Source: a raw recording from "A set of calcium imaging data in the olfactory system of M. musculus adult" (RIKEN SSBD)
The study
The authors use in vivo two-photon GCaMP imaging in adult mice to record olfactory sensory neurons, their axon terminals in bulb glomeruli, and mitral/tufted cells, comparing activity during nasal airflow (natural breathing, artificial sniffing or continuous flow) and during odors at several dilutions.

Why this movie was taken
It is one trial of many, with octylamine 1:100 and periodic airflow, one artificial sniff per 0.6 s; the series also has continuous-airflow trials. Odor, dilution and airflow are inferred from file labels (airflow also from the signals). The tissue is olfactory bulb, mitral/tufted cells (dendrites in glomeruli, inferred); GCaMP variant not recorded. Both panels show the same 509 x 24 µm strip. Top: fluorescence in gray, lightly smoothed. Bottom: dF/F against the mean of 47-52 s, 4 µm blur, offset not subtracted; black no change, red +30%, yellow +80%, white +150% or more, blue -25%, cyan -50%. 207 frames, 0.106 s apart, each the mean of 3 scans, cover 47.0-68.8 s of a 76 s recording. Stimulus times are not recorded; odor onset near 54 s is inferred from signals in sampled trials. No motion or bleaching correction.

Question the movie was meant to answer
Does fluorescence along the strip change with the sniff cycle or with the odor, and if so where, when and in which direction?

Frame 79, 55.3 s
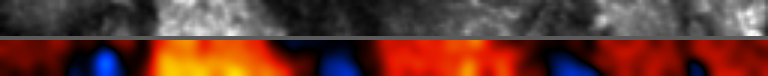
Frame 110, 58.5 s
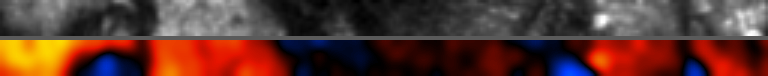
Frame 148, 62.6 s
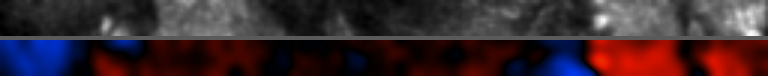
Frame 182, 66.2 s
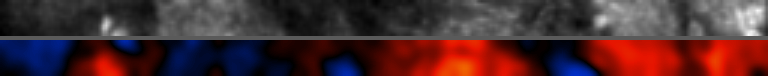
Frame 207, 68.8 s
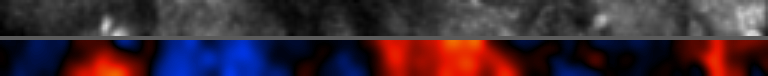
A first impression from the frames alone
One slow upward ramp carries the structures from odor suppression to strong sniff-locked pulsing, without a break at odor offset. The kymograph shows an abrupt fall at about 54.6 s, deepest at about 55-56 s. The suppression then shrinks steadily while odor is still driving the neighbours. The signal crosses baseline near 60 s, slightly before the inferred end of odor drive at about 60.5 s, and the pulses keep growing until 68.8 s, with little of this rhythm before odor. The deepest points during odor repeat every 0.6 s and fall near the first territory's peaks; the later maxima fall near the other territories' trough. The sniff phase therefore seems largely preserved while mean level and modulation depth change. A brief offset rebound should not start during odor or keep growing for 8 s. Inference: a slow change in inhibition or excitability (neuromodulation, lasting disinhibition, intrinsic depolarization) lets a previously hidden late-phase input through. My earlier notes say all four trials show the reversal but only periodic airflow gives clear late pulses, so the slow state change and the sniff pacing look separable. A slow, sniff-modulated change of depth remains a serious alternative.

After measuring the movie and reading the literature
Smell-silenced spot slowly starts pulsing with sniffs
In two of two recordings with artificial sniffs, a small bright spot in a mouse's smell-processing brain region dimmed when an odor arrived, brightened abruptly when it ended, and pulsed with the sniffs more and more strongly from during the odor until at least 8 seconds after it.

First, the limits: odor duration was never varied, there is no blank odor and no depth control, and all four trials are one strip, so cause and mechanism are untested. The first reader's single unbroken ramp is not what the mean shows.

In the dark gap near the left end lie two small structures. The clearer one, s1, is nearly steady in clean air although a distant territory pulses with every artificial sniff. Octylamine dims it by about 20-45%; it recovers during the odor and ends bright.

Its mean jumps at odor offset in 4 of 4 trials, by 0.20-0.44 dF/F, beyond placebo cuts. A smooth curve competes in two trials, until slopes may differ across offset. This looks like the known rebound of suppressed bulb cells.

Its sniff-locked amplitude behaves differently. In 2 of 2 periodic-airflow trials it rises from 0.04-0.05 to about 0.4. It grows significantly within the odor period and within the post-odor period, and any step at offset is within about +/-0.08. A change of slope at offset is not excluded. Phase is largely kept from late odor on. In 2 of 2 continuous-airflow trials the post-odor mean is raised but the pulses are absent, so the two are separable.

The neighbour s2 agrees only partly: its pulses grow after odor in 2 of 2 periodic trials, but during odor in 1 of 2, and its mean jump clears all placebos in 2 of 4. The claim is therefore kept to s1.

Processing does not explain it. Sampling and three-scan averaging alter a constant rhythm by 1-3%, clipping is negligible, lateral sniff-locked shift is about 0.15 px at most, and the pulse map has the structures' shape. Depth motion is unmeasured but would have to spare the clean-air period.

The best reading (inference) is offset rebound plus slowly growing transmission of airflow-paced input. Counter-evidence: in continuous trials odor-paced modulation also grows during the odor and collapses at offset, so some early growth may be a recovering signal chopped by odor pulses. The left end shows weak post-odor pulses near s1's phase, compatible with changed sensory input. A neighbour's loss of sniff pulses suggests disinhibition, but it drops abruptly while s1 ramps.

Suppression with rebound is in print for juxtaglomerular cells (PMC3578271) and inverted post-odor activity for glomeruli (PMC13066794). What is left as new is the amplitude that grows through offset while the mean jumps. I did not find that in the passages read; the probable source paper could not be opened. Two trials of one structure make it a lead.

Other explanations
1. One slow state change carries mean and pulses (first reader). Against: mean jumps at offset in s1 4/4; raised mean without pulses 2/2 continuous. For: amplitude itself has no detectable step, and a smooth curve fits the mean fairly well in 2/4. About 0.1.
2. Ordinary offset rebound with recovering baseline activity, no separate gain change: growth during odor is recovery from suppression, growth after offset is rebound, joined by chance. For: slope change not excluded, with opposite sign in the two trials; s2 in other2 grows only after offset. Against: no step in s1 amplitude, and 8 s of growth. About 0.2.
3. Disinhibition from the T1 territory, which loses its clean-air pulses after odor (0.31 to 0.02 main; 0.28 to 0.06 other2). Against: T1 drops abruptly at offset, s1 ramps and already grows while T1 is strongest. Possible contributor.
4. Changed sensory-neuron input or adaptation. For: weak post-odor pulses at the left end approach s1's phase (0.12 vs 0.21 main; 0.39 vs 0.45 other2). Untested, no terminals imaged; open as a cause within the best explanation.
5. Sniff-locked motion. Lateral is small, shape kept, no such pulses before odor under the same airflow, and different phase from neighbours. Depth unmeasured. About 0.05.
6. Bleed-through, clipping, sampling beat. Tested and insufficient. Below 0.03.

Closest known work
PMC3578271 (opened: passages and one section), nearest at cell level: juxtaglomerular cells inhibited by odor, 4 of 7 recorded with rebound firing above prestimulus after offset; OFF cells follow offset when duration is varied. Same: suppression then rebound. Left as new: sniff-locked pulse amplitude growing through offset while the mean jumps.
PMC13066794 (opened: passages), nearest at glomerular level: mouse mitral/tufted GCaMP6f, elements suppressed during odor become active after it, lasting long after offset. Same: inverted, lasting post-odor activity. Differs: awake, glomeruli, no sniff-phase decomposition in the passages read.
PMC8059884 (opened: passages): facilitating and suppressive inhalation-linked glutamate drive during odor; growth through offset not seen in the passages read.
PMC6597857, PMC7378796, PMC6397952, PMC3610170, all opened as passages: inhalation-linked suppression, sniff-locking, concentration-decrement cells, and sniff bursts that mimic offset responses; none of the passages read shows this growth.
None was read in full.

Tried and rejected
One unbroken ramp for the mean: rejected for s1 in 4/4, with the quadratic caveat. Same statement for s2: not established, 2/4. Baseline crossing before offset as general: clear only in main. Amplitude step at offset: not found, 95% bounds about +/-0.08 in s1; slope change not resolved. Sampling beat and clipping: too small. Bleed-through: rejected by map and phase. Lateral motion: too small (first attempt, a check, failed on a library argument). T1 loss as sole cause: time course does not match. Simple scaling with mean brightness: ratio rises, though in main it is roughly flat (0.18-0.27) from 59 s on, so there late growth partly tracks the mean. Recovering dF/F by inverting display colours was not used.

